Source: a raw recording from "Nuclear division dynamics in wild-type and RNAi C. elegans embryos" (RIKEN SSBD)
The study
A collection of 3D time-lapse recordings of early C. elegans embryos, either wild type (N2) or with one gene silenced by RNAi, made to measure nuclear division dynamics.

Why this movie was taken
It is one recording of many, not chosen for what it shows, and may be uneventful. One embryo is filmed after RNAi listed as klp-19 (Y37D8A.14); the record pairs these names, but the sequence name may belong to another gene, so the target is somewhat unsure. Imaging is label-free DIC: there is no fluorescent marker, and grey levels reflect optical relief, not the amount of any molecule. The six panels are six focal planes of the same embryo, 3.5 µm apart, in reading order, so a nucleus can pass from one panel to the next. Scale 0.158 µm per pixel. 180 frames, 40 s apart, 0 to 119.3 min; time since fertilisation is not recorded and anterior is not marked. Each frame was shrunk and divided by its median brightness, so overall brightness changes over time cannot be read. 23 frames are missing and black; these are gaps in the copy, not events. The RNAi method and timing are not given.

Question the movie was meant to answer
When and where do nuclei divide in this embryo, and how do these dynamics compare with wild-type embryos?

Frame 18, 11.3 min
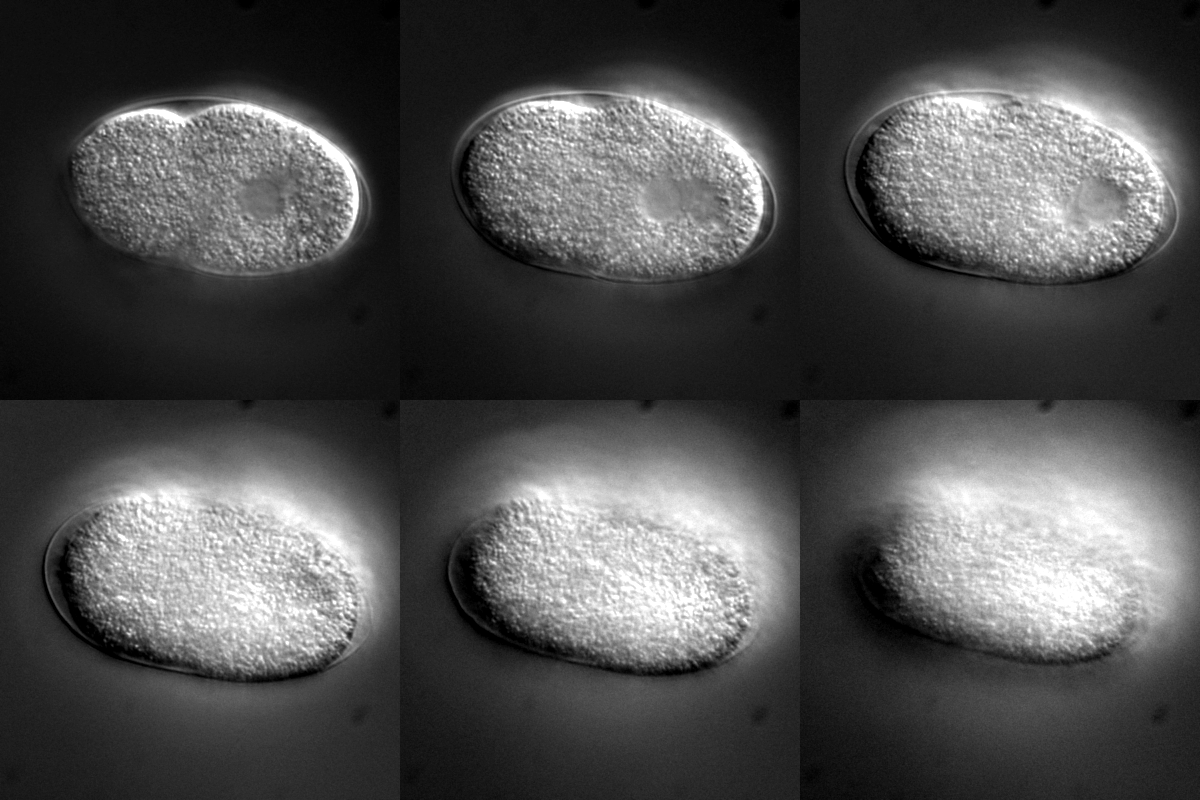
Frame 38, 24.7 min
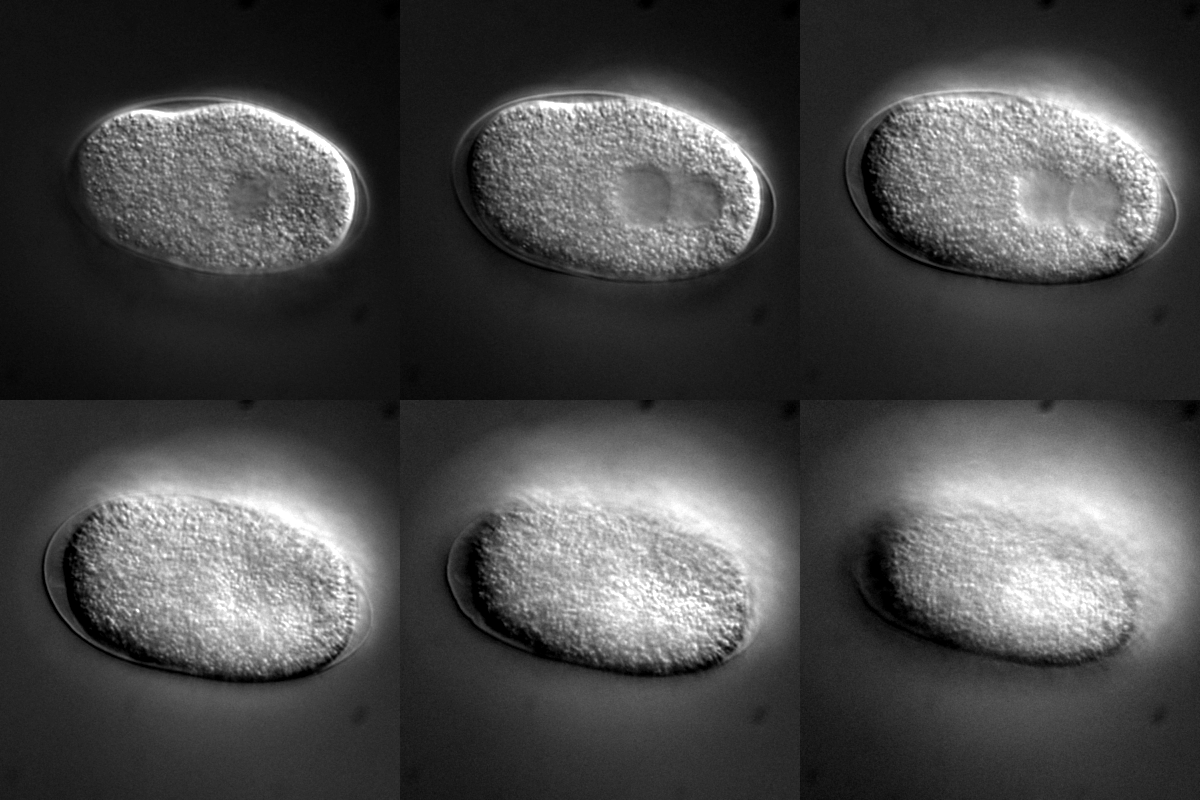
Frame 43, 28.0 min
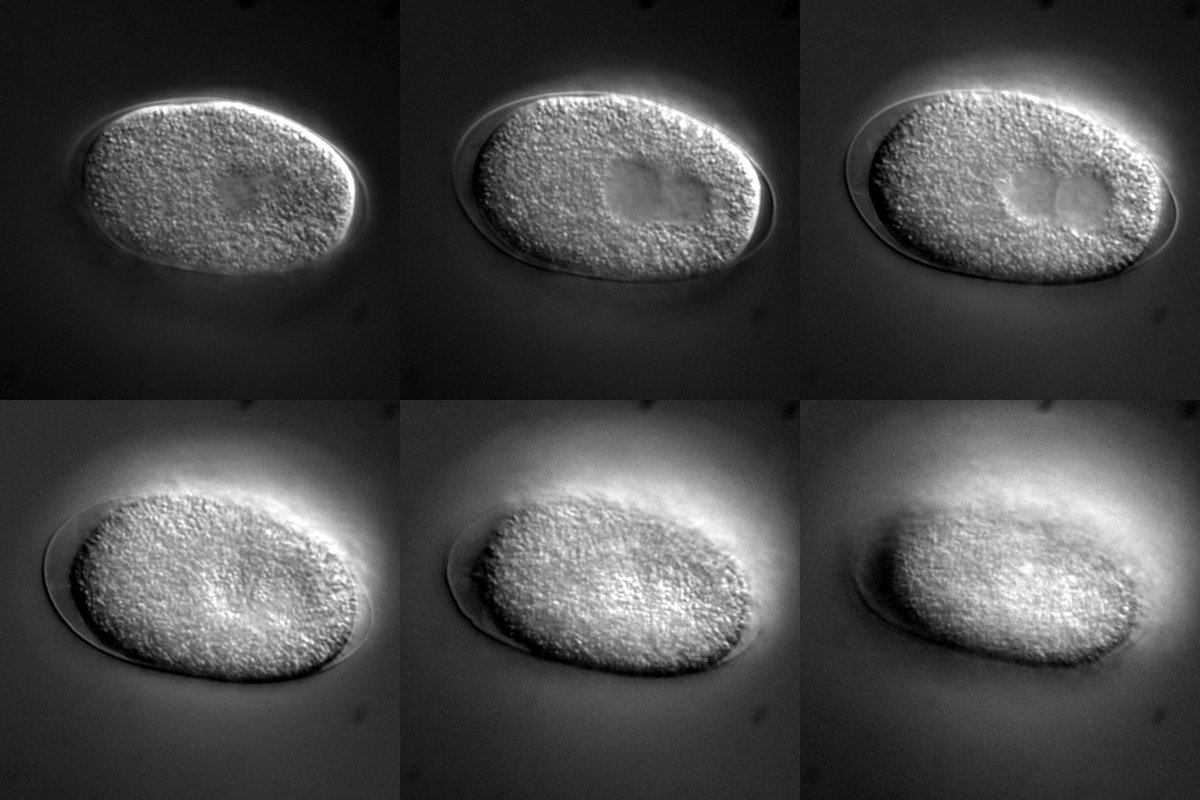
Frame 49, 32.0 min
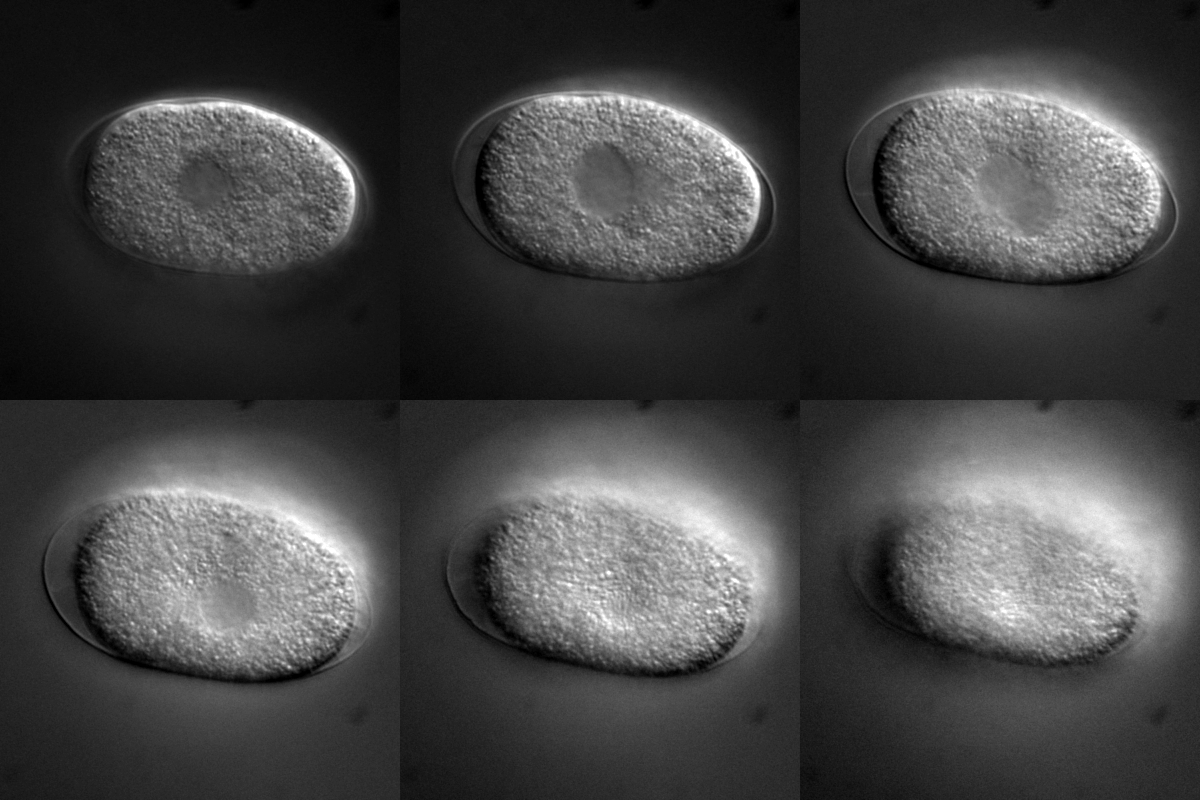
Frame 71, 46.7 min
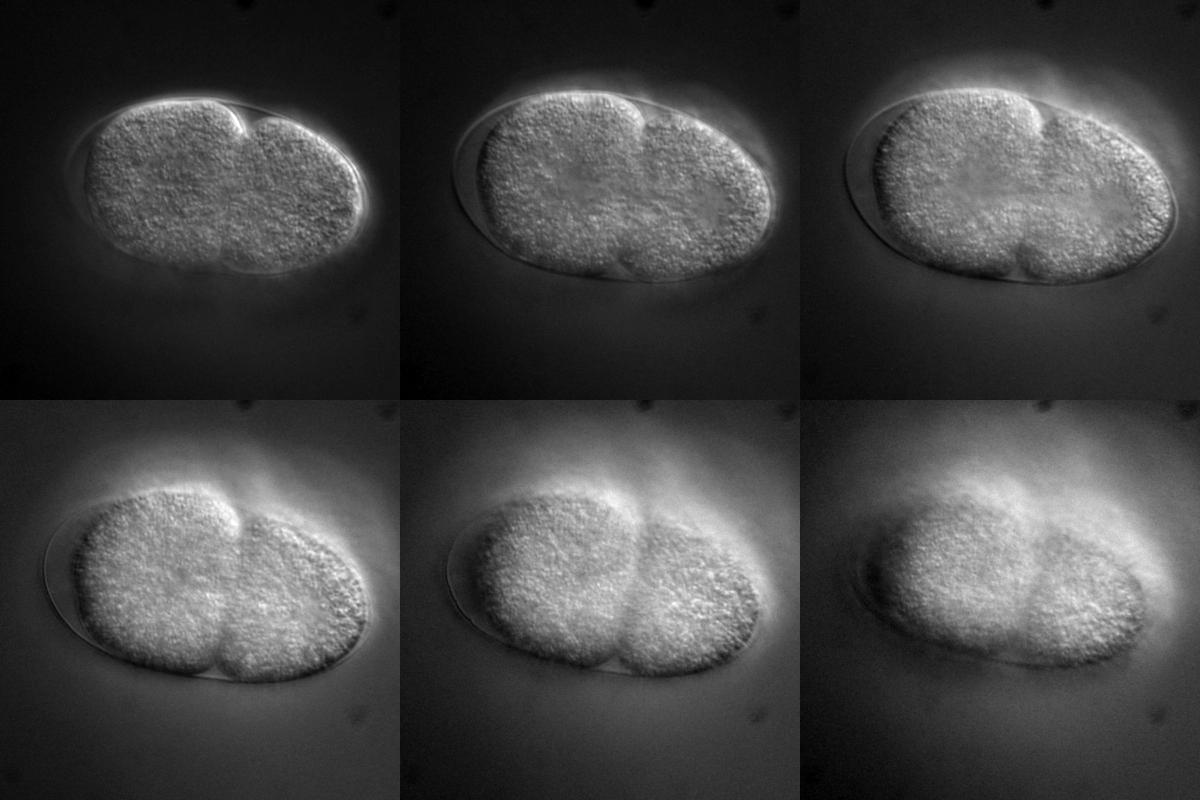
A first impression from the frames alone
Slowing is stage-selective: pronuclear migration and mitosis run near normal, while the stretch between them is several-fold longer. A pronucleus shows at the posterior cortex by 3 to 4 min, and the pair adjoins by about 9 min, so migration takes only a few minutes. The pair then waits until about 38 to 40 min for envelope breakdown, some 30 min against about 5 min in the one wild-type recording noted. Breakdown to first furrow is about 6 min against 4. AB repeats the pattern: about 30 min from the first furrow to breakdown, then a furrow within about 4 to 7 min. Cool conditions should slow all steps by a similar factor, so a uniform temperature effect fits poorly as the only cause. A selective limit on S phase, prophase or mitotic entry (a checkpoint, slow CDK1 activation, or an ATP shortage that delays mitotic entry) is a guess that fits better. A KLP-19 chromosome-alignment defect would be expected to act mainly inside mitosis, where this embryo is least delayed.

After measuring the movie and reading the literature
One zygote stalls before its joined pronuclei centre
In one treated worm embryo the two parental nuclei met and then stayed near the rear for about 17 minutes before moving to the centre and dividing, but a second embryo given the same treatment did not do this, and in the next cell cycle all stages were slowed about two- to three-fold rather than selectively.

The evidence against comes first: of two embryos given this RNAi, only one shows the stall, and its cause could not be tested. The second embryo takes 4.8 min from pronuclear meeting to envelope breakdown and is otherwise 1.0-1.4-fold wild type.

In a normal zygote the pronuclei meet near the posterior, move to the centre within minutes, and lose their envelopes at mitosis. Here they meet at about 9 min and stay 17.6-19.4 um from the posterior end from 10.0 to 26.7 min. They then centre over about five minutes, and the envelopes break down at about 39 min. The same tracker sees prompt centring in both other movies that start early enough, one wild type and the second RNAi embryo. Meeting to breakdown is 29.7 min against 4.3 in that one wild type.

This much of the first reader's claim is real for one embryo. The rest is not. Breakdown to furrow is about 1.9-fold longer in the zygote, 2.1-fold in AB and 2.2-fold in P1, and centring itself runs 2-3.5 times slower once begun, so mitosis and movement are not near normal. The egg pronucleus is never seen approaching, so migration cannot be timed. AB interphase is 2.6-fold longer, which cannot be told from its mitosis at 40 s sampling with missing frames. Daughter nuclei also reform late, by eye.

Could the data handling produce it? Missing frames cannot, as intact nuclei are visible through 36.7 min. Brightness scaling does not move nuclei, and the mean focal plane of the pair stays near 2.1-2.5 during the standstill. Event times were read by eye and unblinded, and 3.5 um planes underestimate nuclear size early.

The best account is a late pre-mitotic programme in the first cycle on top of general slowing; this is inferred. The nearest opened work is replication stress, which spares migration, lengthens meeting to breakdown, and delays the zygote more than P1 and P1 more than AB (PMC5058509). What is left as new is a standstill before centring in one embryo. Cold alone fits the two-cell stage tolerably and the zygote poorly; the idea that cold slows all steps alike is unsafe (PMC12394406). A KLP-19 defect is unlikely (PMC10634869). I recall, without a tool result, that Y37D8A.14 is a cytochrome oxidase gene, which would make energy shortage attractive; a sick single embryo remains a serious rival. The record has no timings, and the dataset's paper was not found.

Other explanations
1. Sick, hypoxic or poorly mounted single embryo, unrelated to the target (25%). For: the same-RNAi embryo is near normal. Against: it keeps dividing, AB before P1. Not testable with these movies.
2. Cool temperature alone (15%). For: two-cell ratios of 2.1-2.9x fit one factor near 2.5; interphase and M phase scale differently with temperature in frog extract (PMC12394406), so the first reader's premise that cold slows all steps alike is unsafe. Against: 6.9x vs 1.9x in one cell; 2.6x at the reported Q10 of 2.8 needs about 9 degrees of cooling (my arithmetic). Recording temperature is not in the record.
3. Energy shortage acting on the motors that centre the pair (20%, overlaps the main account). For: standstill before centring, and centring 2-3.5x slower once begun. Against: the pair does move after a long standstill, which suggests a late start more than weak motors; NEBD is late too.
4. ATR/CHK-1 replication checkpoint in particular (15%, subset of the main account). For: stage and cell order. Against: no marker; a standstill before centring is not described in the HU passages read.
5. KLP-19 alignment defect (5%). Against: klp-19(RNAi) NEBD to anaphase 185 s vs 166 s (PMC10634869).
6. Missing frames or processing (under 2%): intact nuclei seen through 36.7 min, no duplicated frames.
Percentages overlap and are judgements.

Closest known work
Nearest: PMC5058509 (opened). Hydroxyurea lengthens pronuclear meeting to NEB but not migration (mid-migration to NEB about 300 s to nearly 1400 s), with P0 delayed more than P1 and P1 more than AB. Same: stage and cell order. Different: drug or UV. Left as new: a standstill before centring with slowed centring, in 1 embryo.
PMC11961639 (opened): partial CDK-1 or PLK-1 loss delays both cells, P1 more; relative difference about 25% (wt 15%). Here about 22% vs about 16% in these wt.
PMC12394406 (opened): interphase and M phase scale differently with temperature in frog extract.
PMC10634869 (opened): klp-19(RNAi) barely changes NEBD to anaphase.
PMC1343549 (opened): anoxia arrests blastomeres in interphase, prophase and metaphase; arrest, not slowing.
PMC2660839 (opened): respiration RNAi in adults; no embryo timing in the passages read.

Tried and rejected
Outline-concavity depth for furrow and pseudocleavage: failed, it followed the eggshell, so persistence of the cortical notch is by eye only and no longer used as evidence. Whole-embryo texture minimum: useful for P0 NEBD, ambiguous after two cells because asters are also smooth. Region-limited texture for AB/P1: AB decline 74-77 min, but asters are smooth too and nuclear reformation was not detected. Pair tracker: detects centring in both comparison movies, so its standstill in the main movie counts; it mixes the two pronuclei before meeting and is not used there. Duplicate frames: none. Literature searches for embryo timing of this gene found nothing.

